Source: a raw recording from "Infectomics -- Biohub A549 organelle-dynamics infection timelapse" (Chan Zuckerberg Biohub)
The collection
Live A549 human lung adenocarcinoma cells carrying fluorescent reporters are filmed on Mantis, a correlative label-free and light-sheet microscope, to follow organelle dynamics with and without flavivirus infection. This experiment has 30 fields of Zika virus infection (MOI 5) and 6 uninfected fields, all from well D6.

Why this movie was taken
It is one of the uninfected control fields (no virus or vehicle). Left panel, fluorescence: green, G3BP1 (cytosolic; gathers in stress granules); magenta, pAL17, a viral infection reporter. From general knowledge, not the record, such sensors are anchored in the endoplasmic reticulum and enter the nucleus once cut by viral protease. Right panel: label-free phase of the same field, one plane. 55 frames, 30 min apart, from 3 to 30 h after the other wells were infected (taking the archive's hours post perturbation as the first frame); 0.227 µm per pixel. Fluorescence is a projection that may not span the full cell depth, with gamma 0.7 and fixed contrast; the brightest parts can saturate. No bleaching, drift or focus correction was added. Fields of one well can overlap. The field was not chosen for what it shows.

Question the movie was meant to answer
Without virus, how do the cells, G3BP1 and the infection reporter look and behave over this period, as a baseline for the infected wells?

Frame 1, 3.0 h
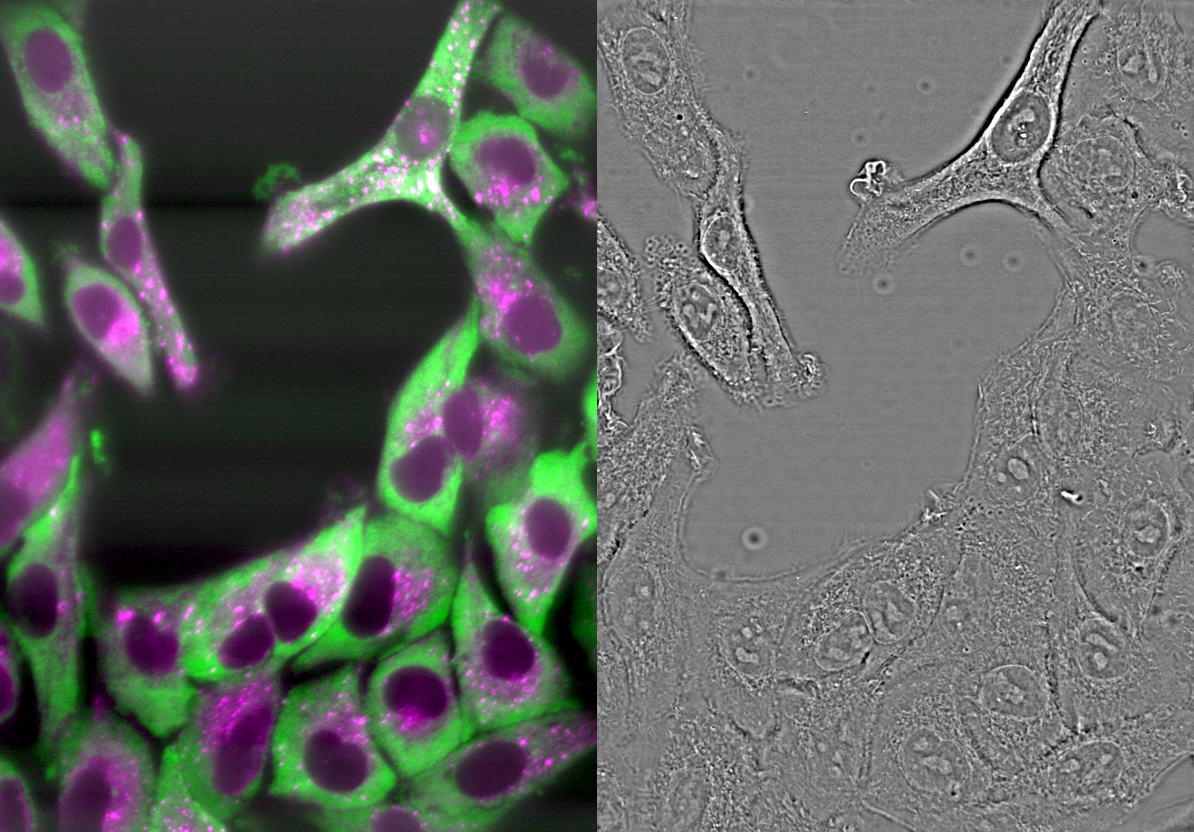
A549 cells, a lung adenocarcinoma line, grow here as a patchy epithelial sheet around an open gap, without virus. Their G3BP1 is an RNA-binding protein that normally stays dispersed in the cytosol. In other work, when stress halts translation and releases mRNA from ribosomes, G3BP1 condenses with that RNA into stress granules, a response flaviviruses can suppress. pAL17 should sit on ER membranes until a viral protease frees it to enter the nucleus, so these cells test how both reporters behave when no protease is present.

The cells look largely unstressed. G3BP1 fills most cytoplasm smoothly and spares the nuclei, with no clear stress granules. The cell arching over the gap carries bright spots, but many coincide with pAL17 and the cell is compact, so they may reflect thickness or vesicles rather than granules. pAL17 gathers in puncta beside nuclei, more clumped than a fine ER network; some is probably in lysosomes or aggregates. Nuclei are dimmer than those puncta but not empty, a baseline that uncut reporter, out-of-focus light or autofluorescence could explain. Expression varies between neighbours, so each cell needs comparing with itself. Phase shows intact nuclei with distinct nucleoli, and flattened or elongated cells bordering free space they could spread into.

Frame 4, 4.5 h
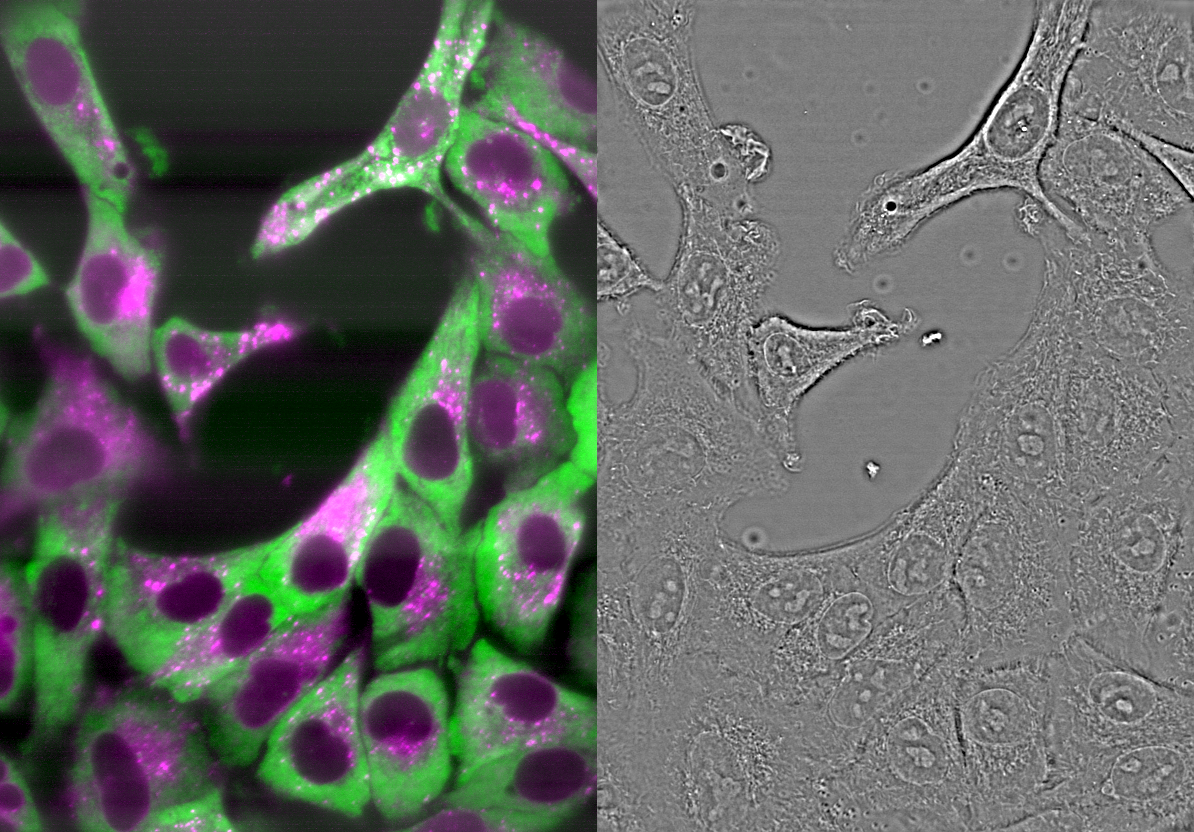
The sheet is reorganising by migration, with no sign of stress. The slender cell at the gap's edge pushes out a side arm by 3.5 h, pulls in its long rear process by 4.0 h, and ends compact and triangular. Its pAL17 puncta crowd into the new arm, so these bodies travel with the cytoplasm. Its former neighbour and a cell with little G3BP1 flatten into space it left, narrowing the gap from that side. This fits actin-driven protrusion with rear contraction.

On the opposite margin, two nuclei that lay close together separate, and a faint border between them suggests neighbouring cells rather than one binucleate cell. One cell slides along the edge with its dense pAL17 pool ahead of its nucleus, perhaps marking a polarised ER-Golgi region. The smooth concave margin suggests tension, possibly from an actin cable as in other epithelia.

G3BP1 stays diffuse in most cells, and nuclear pAL17 shows no clear rise. The arching cell's spots persist through the remodelling.

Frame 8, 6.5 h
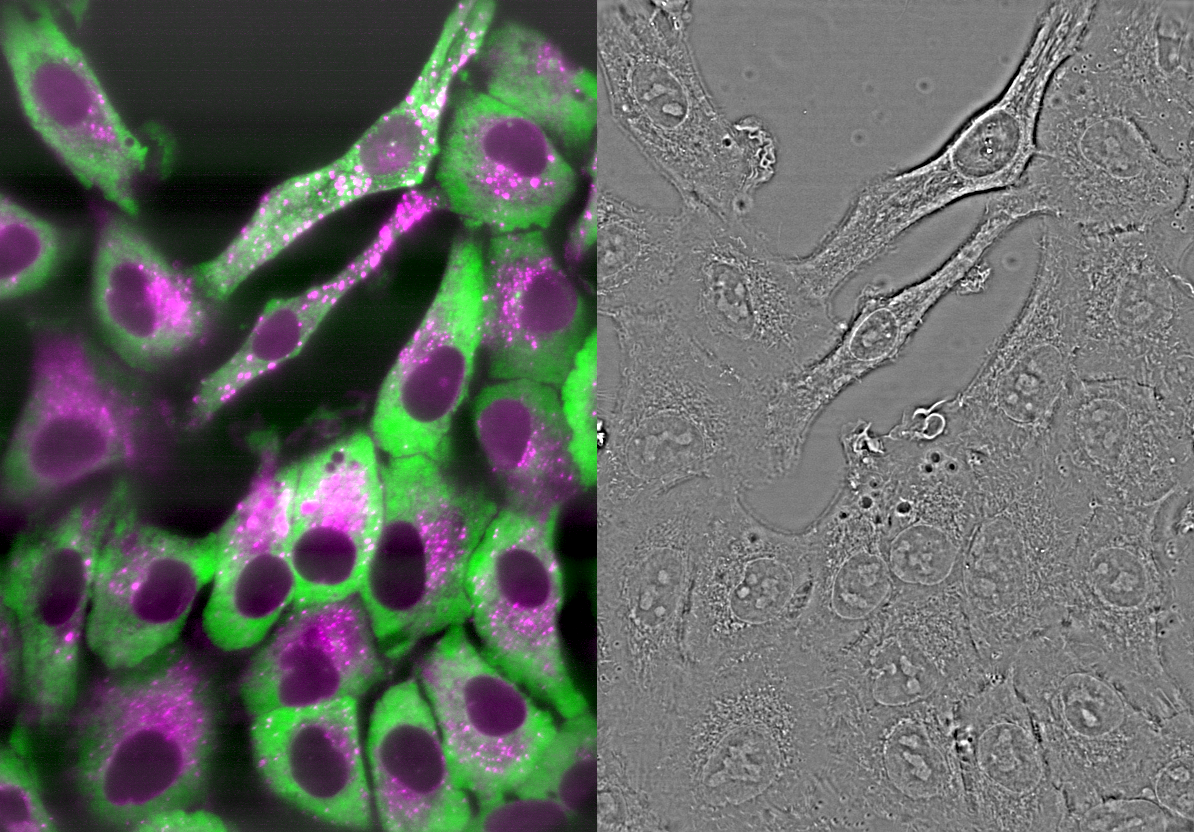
The cells are closing the gap by crawling and bridging, still without stress. The slender cell drives its puncta-rich arm across the gap, nearing the arching cell's base by 5.5 h, then stretches into a bipolar spindle. The arching cell loses its side foot, while its free arm broadens and reaches a neighbour on the opposite side.

Along the lower margin, two adjacent cells turn to face the gap. One swings its dense pAL17 pool from along the edge to directly ahead of its nucleus; the other gathers its scattered puncta on the same side by 6.0-6.5 h. This supports a polarised front-rear axis, perhaps with ER-Golgi and endolysosomes ahead. Much of the smooth concave edge gives way as they advance, so protrusion now outweighs any cable tension there. Dark round bodies near this front, a few excluding both reporters, appear from 6.0 h and could be macropinosomes or other vacuoles.

G3BP1 remains diffuse in most cells and nuclear pAL17 shows no sustained rise: migration alone can relocate the reporter without resembling cleavage.

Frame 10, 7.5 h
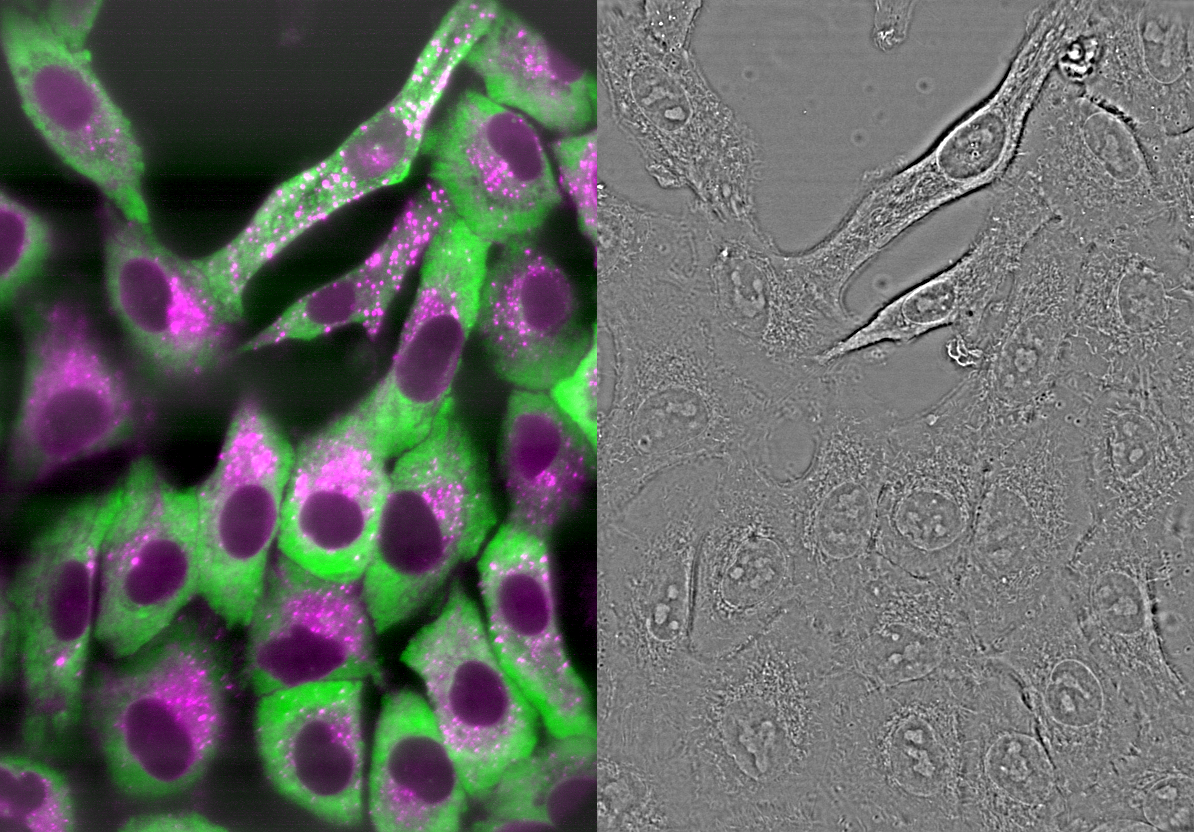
The sheet is closing the lower gap from its far end, and the slender cell crosses by stretching, then letting go behind. At 7.0 h its leading arm spreads beside the arching cell's base while its rear thins and lengthens, as if still anchored. By 7.5 h that rear has snapped shorter, the nucleus has jumped forward and the pAL17 puncta have fanned out ahead of it. This stick-slip pattern suggests actomyosin pulling until rear adhesions fail.

The paired front cells keep their pAL17 pools ahead of the nucleus as they advance. Phase shows thin lamellae over much of the former gap, where G3BP1 looks dark, probably because so little cytosol fits. Three openings remain at 7.5 h: a small oval hole, a larger one just below the slender cell, and one between it and the arching cell. The roughly ten dark bodies of 6.5 h give way to about one larger body in each front cell at 7.0 h and none at 7.5 h, as expected if macropinosomes fuse and then shrink, rather than lasting vacuolation.

One front cell's G3BP1 forms a smooth crescent behind its nucleus, probably cytosol displaced by organelles rather than granules. Nuclei show no sustained pAL17 gain.

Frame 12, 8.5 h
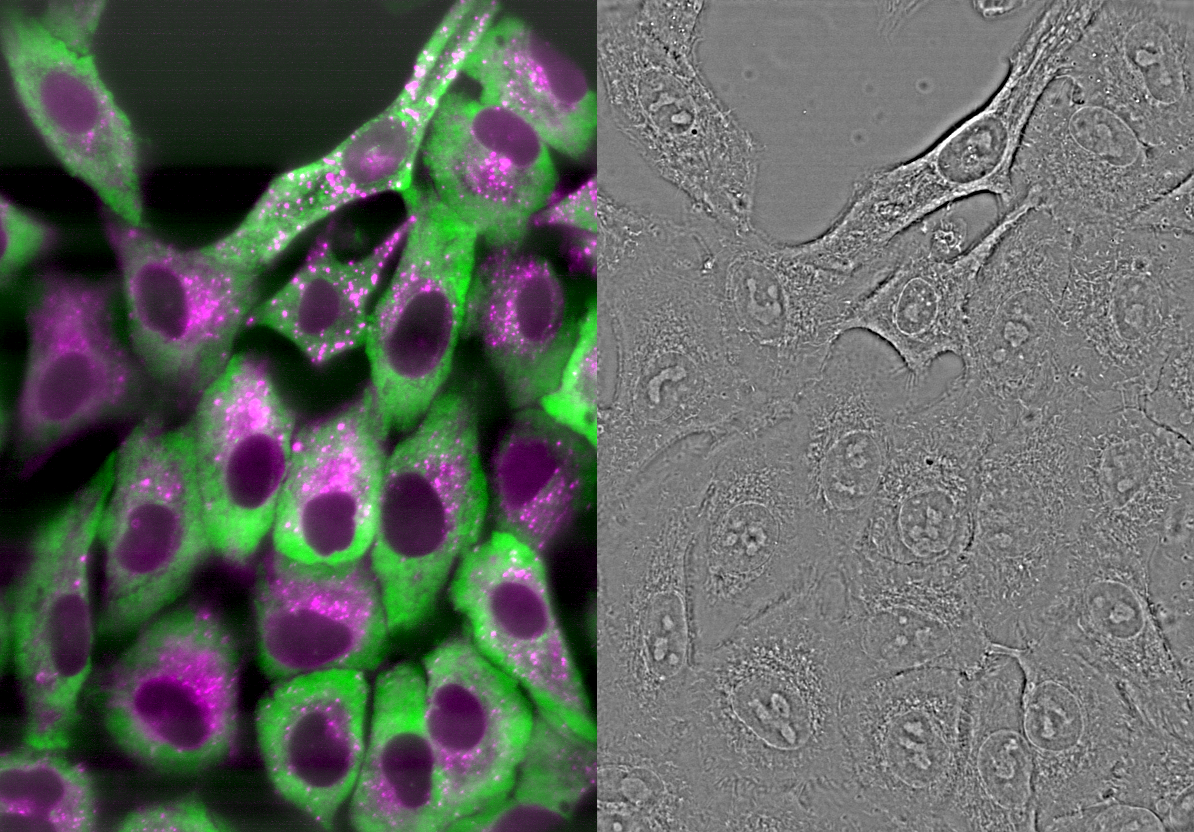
The slender cell has stopped its stick-slip crossing and is settling into the space it bridged. By 8.0 h it flattens and extends a foot toward the advancing front cells. By 8.5 h it is a star with smooth concave edges strung between attachment points, a shape expected when contractile cortex pulls between adhesions. Its pAL17 puncta now surround the nucleus instead of crowding ahead of it, consistent with lost front-rear polarity.

The small oval hole is no longer visible in phase, and the other openings have shrunk to pockets under the star's concave edges and a narrowing slot beside the arching cell. The left front cell carries its nucleus and pAL17 pool forward, while its neighbour's nucleus lags and becomes notched as cytoplasm fills in ahead, probably from local crowding or cytoskeletal force. G3BP1-rich cytosol thus appears to follow the thin lamellae, though a dark strip remains below the star-shaped cell. The arching cell regains a small side foot, touching its neighbours.

G3BP1 still forms no clear granules, its crescent persists, and pAL17 shows no sustained nuclear gain.

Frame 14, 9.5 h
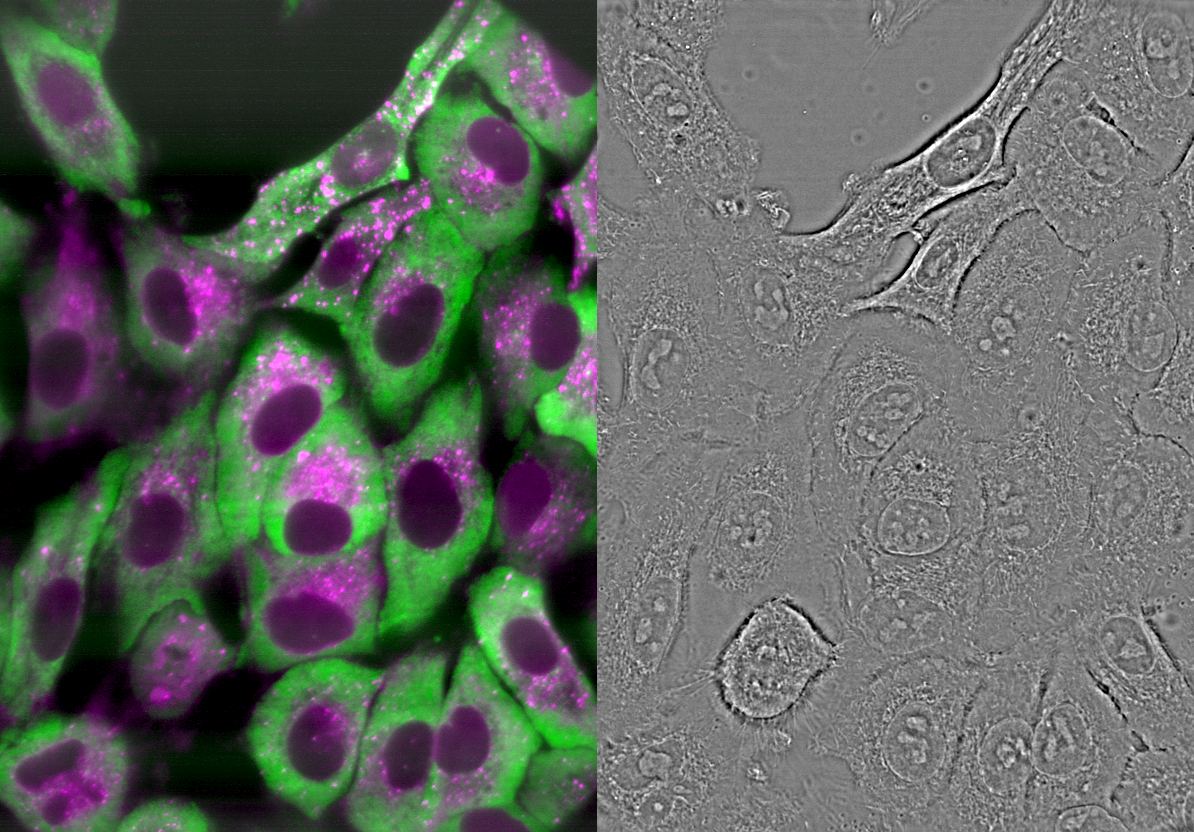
One flat cell on the lower left of the sheet has rounded up, probably for mitosis. It is still spread, with a clear nuclear outline, at 9.0 h; by 9.5 h it is compact and high-contrast in phase, with fine fibres radiating to the substrate as retraction fibres do. Mitotic cells raise cortical tension and pressure while releasing most adhesions. Its nucleus no longer stands out as a clean dark oval, and pAL17 lies in patches across the cell's middle. Envelope breakdown could explain this without protease, though overlapping cytoplasm could too. Early death or detachment remains possible until chromosomes or daughters are seen.

The slender cell is repolarising from its star shape: its lower feet shorten by 9.0 h, it closes up against the arching cell, and puncta refill one arm. Even so, at 9.5 h its lower edge is still concave between two short feet, so some attachments there hold and stay under tension. The left front cell advances, while its neighbour's notched nucleus smooths into an oval, so that deformation was reversible. G3BP1 remains diffuse, without clear granules.

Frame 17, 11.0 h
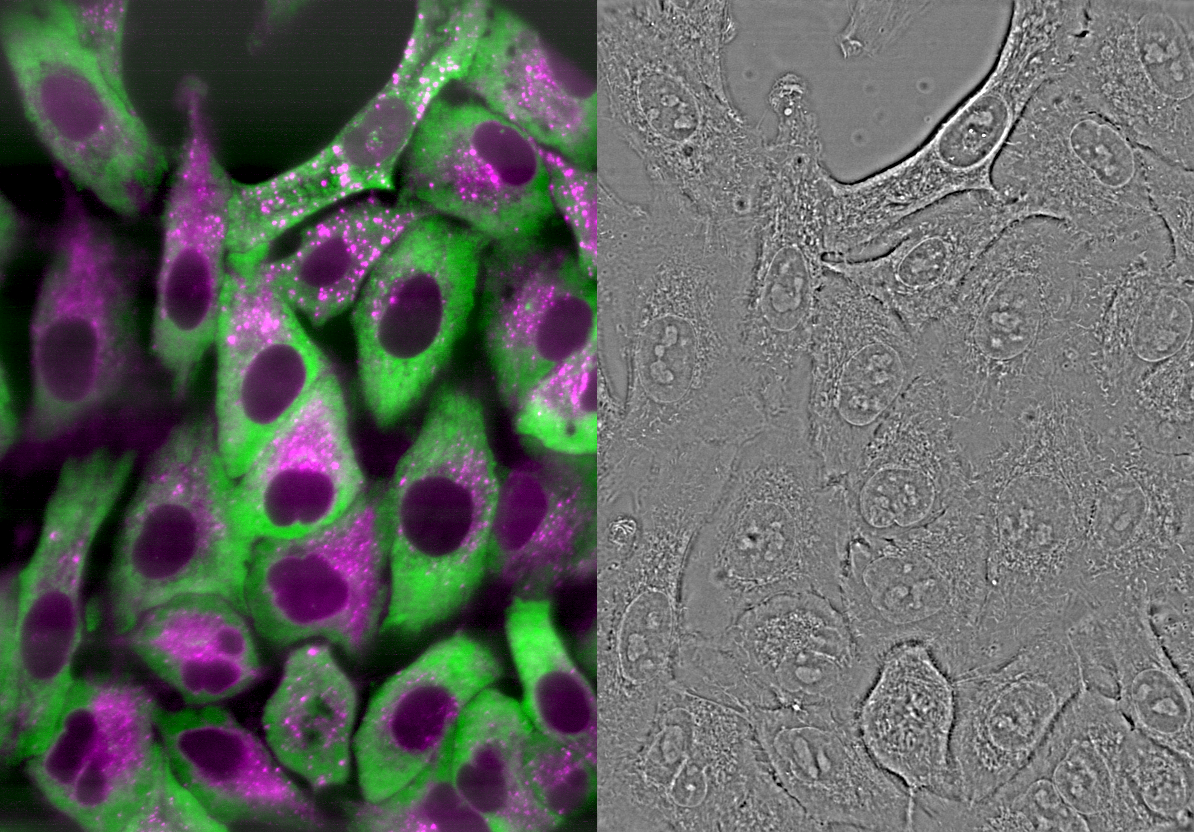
The rounded cell was in mitosis: by 10.0 h it has become two daughters, so death or detachment can be dropped. A bright body at their shared border, probably the midbody, persists while they flatten. Both re-form nuclei that exclude pAL17, so its mid-cell patches fit temporary envelope breakdown rather than cleavage. The upper daughter gathers pAL17 away from its sister, as expected if organelles cluster near the old spindle pole. Its nucleus is lobed, with a separate-looking round part by 11.0 h, either a lobe or a micronucleus from mis-segregation.

A neighbour beside the daughters, spread at 10.5 h, has rounded by 11.0 h and lost its clean nuclear outline, probably entering mitosis. Its dimmer G3BP1 may reflect a taller cell only partly sampled.

A low-G3BP1 cell narrows and sends a long process into the remaining gap, while the left front cell advances behind it. The neighbouring front cell's nucleus is notched again, consistent with renewed crowding or cytoskeletal force. No clear stress granules accompany division or migration.

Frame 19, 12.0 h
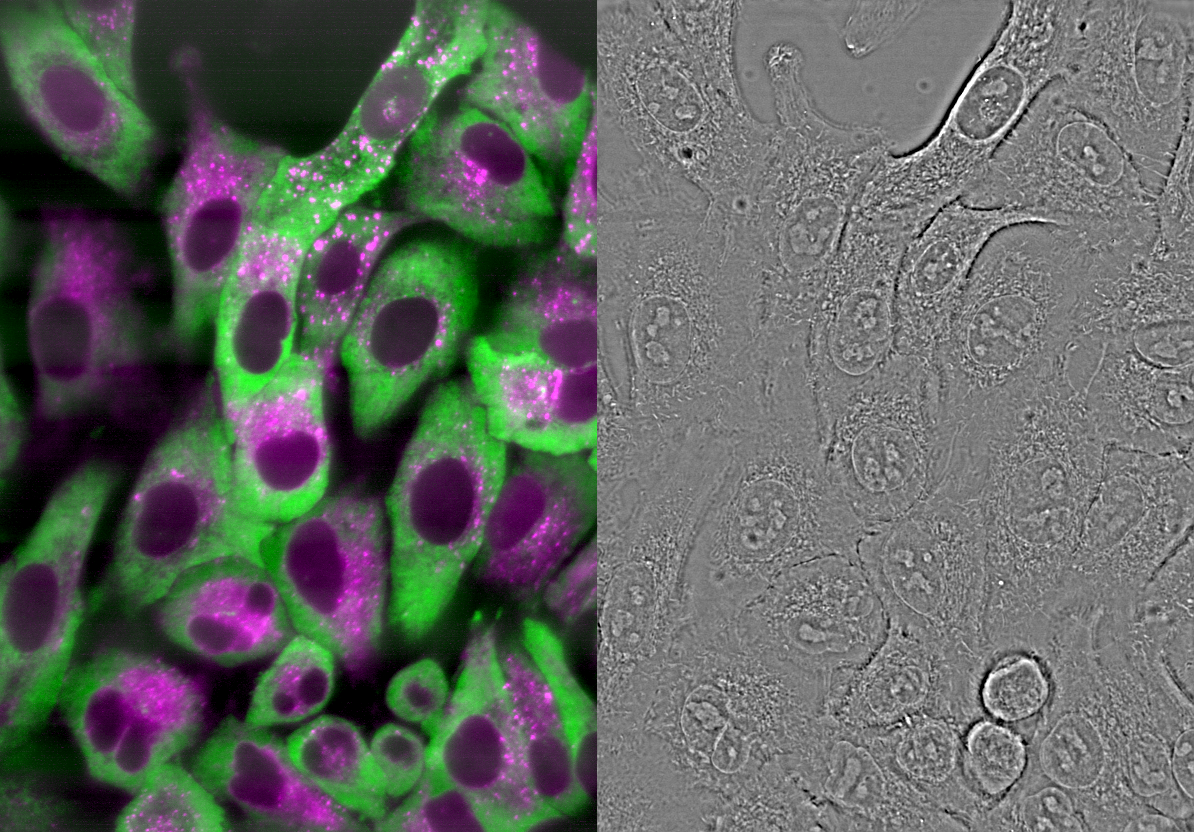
Two neighbouring cells divide about half an hour apart, confirming that the cell suspected of entering mitosis at 11.0 h did so. It has two daughters by 11.5 h, when an adjacent G3BP1-rich cell, still flat at 11.0 h, has rounded up; by 12.0 h that cell too is a pair of small, phase-bright daughters. The older pair is already spreading, and its small nuclear zones have enlarged, as expected when envelopes re-form and import proteins. The upper daughter has two nuclear profiles, either lobes or unequal nuclei. The earlier division's separate round nuclear body also persists, so multilobed nuclei or mis-segregation may belong to this line's uninfected baseline.

At the gap, the low-G3BP1 cell shifts its nucleus forward and broadens against the arching cell's foot, while that foot shortens and thickens. Nuclear notches change position, fitting transient deformation. G3BP1 stays diffuse through both divisions, and interphase nuclei show no sustained pAL17 gain.

